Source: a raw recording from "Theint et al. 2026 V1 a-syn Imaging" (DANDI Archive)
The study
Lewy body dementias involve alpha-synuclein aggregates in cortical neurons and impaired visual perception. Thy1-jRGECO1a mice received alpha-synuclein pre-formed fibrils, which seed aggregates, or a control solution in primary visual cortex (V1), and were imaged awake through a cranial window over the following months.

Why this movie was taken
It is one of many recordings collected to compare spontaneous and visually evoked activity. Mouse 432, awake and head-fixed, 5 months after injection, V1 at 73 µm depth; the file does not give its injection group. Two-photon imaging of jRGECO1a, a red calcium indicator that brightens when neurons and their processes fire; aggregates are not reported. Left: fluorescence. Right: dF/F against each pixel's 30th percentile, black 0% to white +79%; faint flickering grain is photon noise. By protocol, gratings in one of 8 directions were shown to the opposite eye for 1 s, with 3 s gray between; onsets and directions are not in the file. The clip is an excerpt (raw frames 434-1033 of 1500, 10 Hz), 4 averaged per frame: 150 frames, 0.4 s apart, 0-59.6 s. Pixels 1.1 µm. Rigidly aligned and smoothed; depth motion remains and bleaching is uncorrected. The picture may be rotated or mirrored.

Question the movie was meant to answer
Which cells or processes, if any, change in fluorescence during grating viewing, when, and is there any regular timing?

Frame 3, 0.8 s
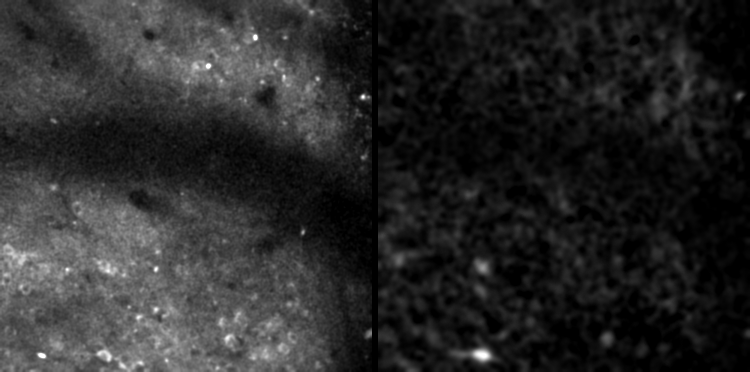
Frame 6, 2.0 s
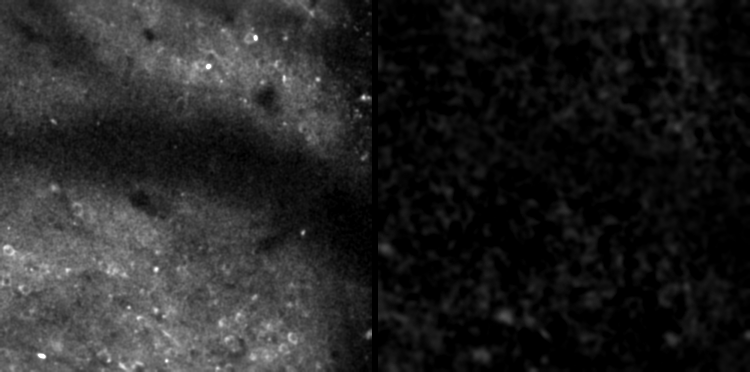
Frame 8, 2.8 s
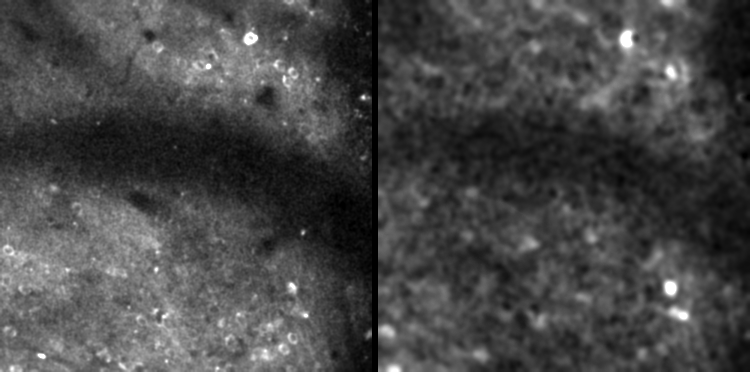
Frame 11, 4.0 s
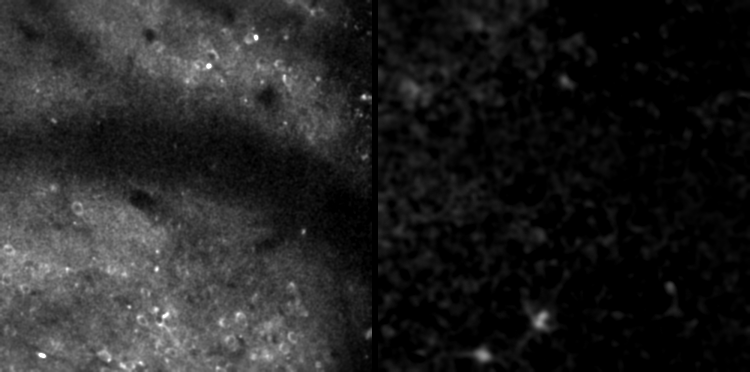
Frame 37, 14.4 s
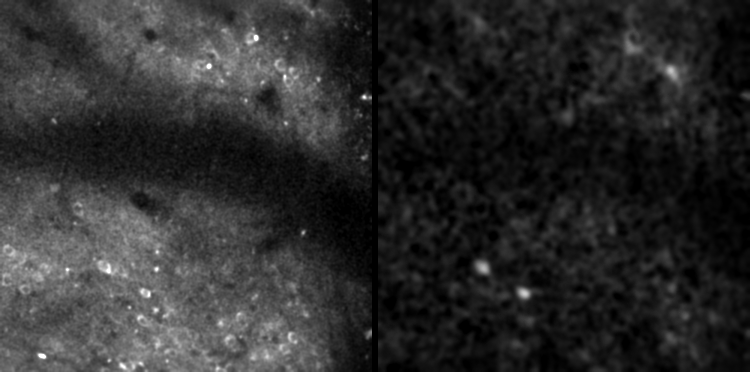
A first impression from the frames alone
A neuron locked to the gap: it fires about half a cycle away from the shared neuropil response. The kymograph shows bouts near 0.8, 6, 9-10, 12.4, 17, 21, 25, 29, 33 and 37 s, so most fall roughly 2 s after a neuropil peak, and the cell is weak at or just after peaks. Repetition over about nine cycles makes coincidence with free-running firing unlikely. Possible causes are suppression by gratings with rebound in gray, an offset response, or drive by the gray screen. A whole-field optical change cannot explain it, because the sign is opposite to the field. Neuropil contamination would work against the pattern. Classing it as suppressed or offset-driven is inference, since onsets are not recorded.

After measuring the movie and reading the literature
A neuron that fires between visual stimuli
One nerve cell in a mouse's visual cortex brightened about two seconds after each shared, probably grating-driven, flash of the surrounding tissue and dimmed around the next flash in nine of nine cycles, then fell nearly silent after about 39 seconds; similar timing appears in about 3 in 100 of the sites examined and fits known neurons that gratings suppress or that fire after gratings end.

What could not be tested comes first: grating times, direction, running, pupil size and injection group are not in the file, so the link to gratings rests on timing alone.

A neuron in the lower half of the field does what the first reader saw, while it is active. The tissue brightens together every 4.0 s, the protocol's 1 s grating plus 3 s gray. In nine of nine cycles the neuron's level just after that peak was below its level before the peak and below its level two seconds later; its maximum came 1.6-2.8 s after the peak, median 2.4 s. A cycle-rotation null survives correction for 58 ROIs (p about 0.006); an autoregressive null gives p=0.0017 but about 0.10 corrected.

It is unlikely to be an artefact. The soma brightens in place, and the pattern is in the raw trace, at several soma sizes and neuropil weights, and without saturated pixels. Sub-0.1 px shifts and sharpness correlate weakly with the cell (|r| up to 0.27), the focus score does not. Extra light at the peak, present even in the vessel, would hide the dip.

The claim has limits. In early cycles the cell stays active through most of the gap. After 39 s it is nearly silent, locking is not significant (p=0.12), and the pre-peak drop appears in two of four cycles. Shared responses halve then and 88% of ROIs vary less, so arousal, adaptation or bleaching may matter.

Gap timing recurs in 14 of 504 automatic ROIs, in the main movie and four of five others, with one hit across five wrong periods. Eight of the 14 are in one recording of the same mouse, the hit in rec_16236023 did not reproduce, and most cases outside rec_16236028 are weak.

The cause is inferred. Decay-corrected drive falls around the peak in seven to nine of nine cycles, favouring suppression by the grating with recovery in gray; rebound above the earlier level is not significant (p=0.16). Several rec_16236028 ROIs look instead like late or offset responders.

The nearest paper opened, PMC7591255, describes suppressed-by-contrast neurons at 1-5%; PMC4537103 and PMC10849505 describe late and gray-period responses. Nothing new in kind is left. The source paper could not be opened. The decisive test is alignment of all 1500 frames to the stimulus log, split by direction and behaviour.

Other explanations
(1) Pure offset or late excitation, no suppression: about 30%. For: in rec_16236028 several gap ROIs have little pre-peak activity (pre-dip only 0.05-0.26 of post-dip in four of eight) and one has pre below dip, so those are mostly late or offset responders. Against, for the main cell: ratio 0.71 and the decay-corrected fall. (2) Free-running firing near 4 s: about 5%. Against: AR p=0.0017, rotation p corrected 0.006, late small events at 49.2 and 53.2 s keep phase. For: selection of one cell, corrected AR p about 0.10. (3) Neuropil over-subtraction, optical dip, motion, focus: <5%. Raw trace shows it; correlations with shift and sharpness are weak and the movements tiny. Light does rise in dark regions at the field peak (vessel +7.4 on 49, dark edge +5.2 on 45), but that opposes the dip. (4) Running, pupil or blink entrained to gratings: about 10%, no logs. Field peak amplitude halves after 39 s and 88% of ROIs vary less, so state, adaptation or bleaching may scale the response. (5) Alpha-synuclein: untestable, group unknown.

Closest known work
Nearest: PMC7591255 (opened in part): V1 two-photon imaging with gratings; states that 1-5% of neurons in visual studies are suppressed by all stimuli ('suppressed by contrast') and names VIP interneurons as a major V1 source. Same: activity lower for gratings than blank; our 14/504 ROIs (2.8%) with gap timing is a similar size, but the definitions differ. Differs: stimulus times and contrast known there; Thy1 labels mainly excitatory cells (established knowledge), so VIP identity is unlikely. PMC4537103 (opened in part): awake mouse V1 late response hundreds of ms after a brief grating flash, lasting about 2 s. Same: delayed activity in gray. Differs: follows an early excitation, orientation-selective, brief flashes. PMC10849505 (opened in part): gray-responsive L2/3 cells, some about 300 ms after gray onset, some ramping over an 800 ms gap. Differs: shorter gaps, sequence learning. PMC5519560 (abstract only): reliable neuropil grating responses. Left as new: nothing in kind; only this instance in this line and preparation.

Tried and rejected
Could not be run, and needed: alignment to stimulus log, direction split, running and pupil control, full 1500 frames. Rejected: neuropil over-subtraction; lateral motion and focus; wrong-period false positives; decay of the previous bout as the whole cause of the dip; saturation. Came out against the reading: late-epoch locking p=0.12 and pre>dip 2/4; AR p about 0.10 after correction; rec_16236023 hit not reproduced; rebound over pre level p=0.16; shift and sharpness weakly correlated with the cell; four or more of eight rec_16236028 ROIs better called offset or late than suppressed. My first corrected-trace-only count gave more anti-phase ROIs and was replaced. Processing: 4-frame averaging makes one cycle exactly 10 frames, and an alias of a fast rhythm is unlikely to give multi-frame swings of this size (inference); the excerpt is 600 of 1500 frames and how it was chosen is unknown, so the 39 s active spell may not be typical; the left panel was used, so the dF/F baseline cannot create the dip.

